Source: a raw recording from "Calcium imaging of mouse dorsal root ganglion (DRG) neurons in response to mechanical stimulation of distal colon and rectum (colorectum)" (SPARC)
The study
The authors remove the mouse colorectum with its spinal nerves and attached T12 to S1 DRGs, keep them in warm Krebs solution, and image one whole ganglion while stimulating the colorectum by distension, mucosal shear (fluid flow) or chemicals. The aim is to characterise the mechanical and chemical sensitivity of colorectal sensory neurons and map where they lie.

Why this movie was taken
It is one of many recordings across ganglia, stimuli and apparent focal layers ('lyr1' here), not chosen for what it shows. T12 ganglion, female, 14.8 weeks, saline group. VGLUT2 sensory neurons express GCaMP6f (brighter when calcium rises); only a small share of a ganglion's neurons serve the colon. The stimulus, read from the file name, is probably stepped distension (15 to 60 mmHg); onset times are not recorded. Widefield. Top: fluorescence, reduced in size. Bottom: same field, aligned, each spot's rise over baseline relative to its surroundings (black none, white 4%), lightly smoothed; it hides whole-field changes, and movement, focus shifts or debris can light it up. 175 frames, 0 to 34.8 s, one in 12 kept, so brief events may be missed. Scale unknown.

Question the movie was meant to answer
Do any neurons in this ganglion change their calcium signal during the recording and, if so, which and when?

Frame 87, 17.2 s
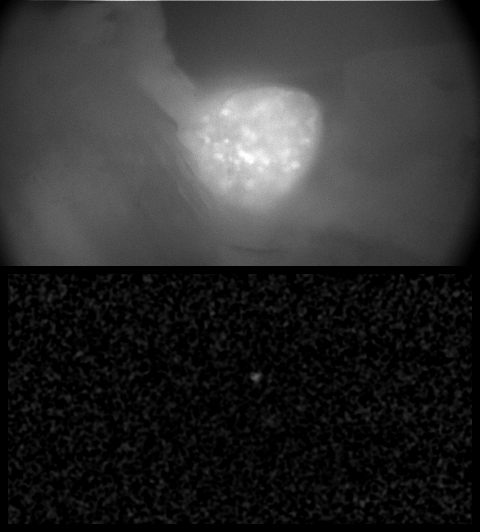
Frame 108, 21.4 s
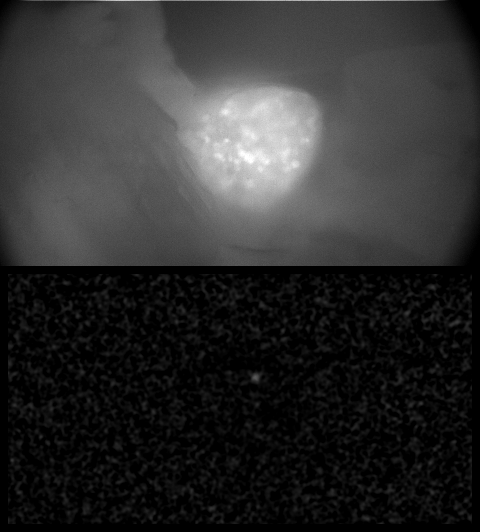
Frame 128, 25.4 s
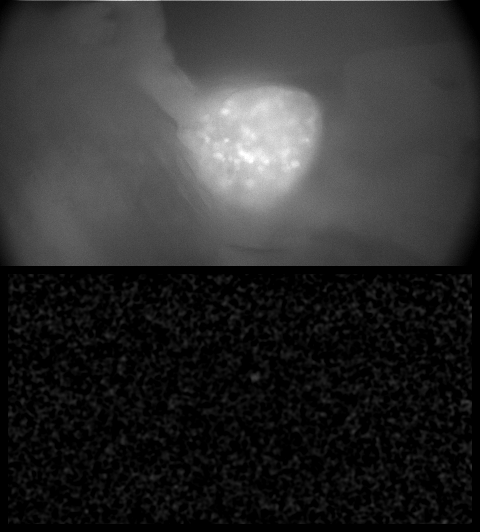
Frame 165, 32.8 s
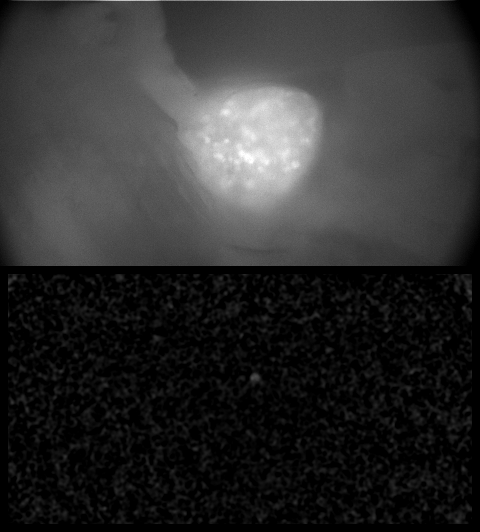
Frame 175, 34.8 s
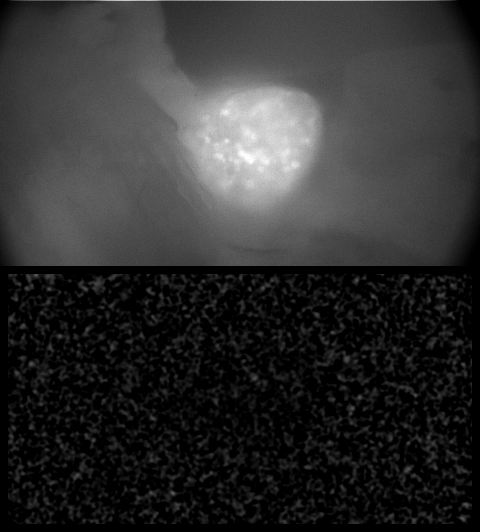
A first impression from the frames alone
One dim neuron steps up and holds a near-flat calcium plateau for at least 23 s. The soma is dark against baseline in the kymograph until about 11 s. It then forms a continuous soma-wide band to the last frame, about 2% over its earlier fluorescence by my notes, while neighbouring somata stay level. A GCaMP6f response to one burst should fade within seconds, so calcium entry must continue or clearance must be unusually slow. Possible causes are slowly adapting or spontaneous repetitive firing, a sustained subthreshold depolarisation, or prolonged release from mitochondria or ER. At this imaging rate a plateau built from spikes cannot be told from one without spikes. The cell's origin in the colon is unproven.

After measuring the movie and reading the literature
A sensory neuron brightens and stays bright
One nerve cell in a mouse sensory ganglion rose about 2% in calcium glow at about 11 s and stayed there to the end of the film; the same cell was bright again at the start of the next-numbered film and then returned to its starting level, and why it did so was not tested.

What cannot be settled comes first: nothing here tests the cause. There is no pressure log, drug block, reference channel or full-rate trace, and everything comes from one ganglion of one mouse.

What is seen is solid. One neuron creeps up from about 8 s, climbs sharply at 11.4-12 s, and holds about 2% above its earlier level until the film ends at 34.8 s. I measured this in the raw images against the local surround. The step is about 16 times the spread of the rest of the ganglion, soma-shaped, without tissue movement at its onset, and persists after later movements end. Thinning the frames again leaves it unchanged. The trace does correlate moderately with displacement (r about 0.45), and small dips at movement edges should not be read as biology.

The cell is not stuck. In the next-numbered film at the same layer it starts near the level where this one ends (1.066 against 1.069), returns to its starting value (1.048) over some 20 s, and rises once more briefly. Whether it stayed up in between is unknown. It shows no plateau in the other four films, at other focal layers, where sensitivity to this cell is unproven.

Does the bowel drive it? Tissue movement lets the distension schedule be inferred; extrapolation puts the 30 mmHg step at about 11.0 s, close to the sharp rise. Against that, the rise began earlier, does not fall on release, gains nothing at 45 or 60 mmHg, and the soma steps at only 1 of 12 inferred onsets across three films. Five other spots, in 3 of 5 films, show slow runs of 9 s or more. Ongoing activity is my best reading, at about 60%. One measurement counts against it: in the shear film three of five active spots, this soma included, rise together at 24.4-24.8 s, so a shared or stimulus-linked cause stays open.

Is the plateau made of spikes? In this type of preparation firing above 0.5 Hz lifts the baseline, so no new mechanism is needed. The plateau flickers no more than control tissue. In simulation, irregular firing, or regular firing up to about 4 Hz, would have shown if each spike's signal faded within a second or so. Fast regular firing, slow calcium or indicator decay, or a non-spiking rise all remain.

The nearest paper opened, PMC7991386, reports evoked baseline rises, and the parts I read mention no such unlocked plateau. What is left as new is one cell's time course. I score it as real but probably ordinary; its colonic origin is unproven. The valve log, full-rate data and a lidocaine or TTX block would settle it.

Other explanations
1) Stimulus-linked response that outlasts the stimulus (about 22%). For: inferred 30 mmHg step at about 11.0-15.9 s (extrapolated from 6.6 s spacing and a small release at 15.9 s); soma +1.2% at that step against controls -0.24 to +0.22%; rises shared by 3 of 5 spots in lyr1_3. Against: roughly 10% chance of landing near one of four onsets; rise begins earlier; no fall at offset, no gain at 45 or 60 mmHg; 0 of 8 steps in other layers, with sensitivity there unproven. 
2) Sustained non-spiking depolarisation or store release (about 12%). For: ripple-free plateau. No direct evidence. 
3) Artefact from focus, movement, debris or normalisation (about 5%). For: r 0.46 with displacement, dips at motion edges. Against: raw signal, soma-shaped, no motion at onset, holds after motion ends, same coordinates in lyr1_3 with reversal. 
4) Irreversible calcium overload or damage (about 1%). Against: returns to baseline in lyr1_3, assuming file numbers give recording order.

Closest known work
Nearest, PMC7991386 (opened): same group, indicator, tissue and distension protocol; electrical stimulation above 0.5 Hz raises baseline GCaMP6f and single-spike transients merge at 4 Hz in most cells. Differs: evoked. 
PMC6513768 (opened, passages): same type of preparation, lumbosacral DRG; summation above 0.5 Hz, return in 1-2 s, accumulated intensity as a proxy for rate above 4 Hz. Differs: evoked; faster return than the 9 s fitted here. 
PMC11017743 (opened, Methods and part of Results): in vivo L4 DRG GCaMP6s; about 10% of control neurons spontaneously active; lidocaine on the nerve blocked most spontaneous transients after CFA and revealed the true baseline. Differs: somatic nerve, in vivo, slower indicator, inflamed. 
PMC6529466 (search result only, not opened): spontaneous L4 activity after nerve transection in rats. 
Left as new: only the particular time course, one T12 soma that steps, holds at least 23 s and decays slowly in the next-numbered file.

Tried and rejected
Processed-panel artefact: rejected, the step is in raw fluorescence. Fall of the surround: rejected. Motion or focus at onset: rejected. Frame thinning: plateau unchanged in three interleaved subsets. Spike ripple: none above control noise. Stimulus locking: 1 of 12 inferred onsets. My own earlier claims, withdrawn after a check: slow plateaus 'in all 5' movies (now >=9 s in 3 of 5) and 'unsynchronised' (3 of 5 spots in lyr1_3 rise together). Several flagged spots in lyr2_3 follow tissue motion (|r| 0.8-0.94) and are not counted. Literature searches found no report of such a step-and-hold soma, but they match only titles and abstracts. Not possible: full-rate data, pressure log, drug block, reference channel, inter-file interval.

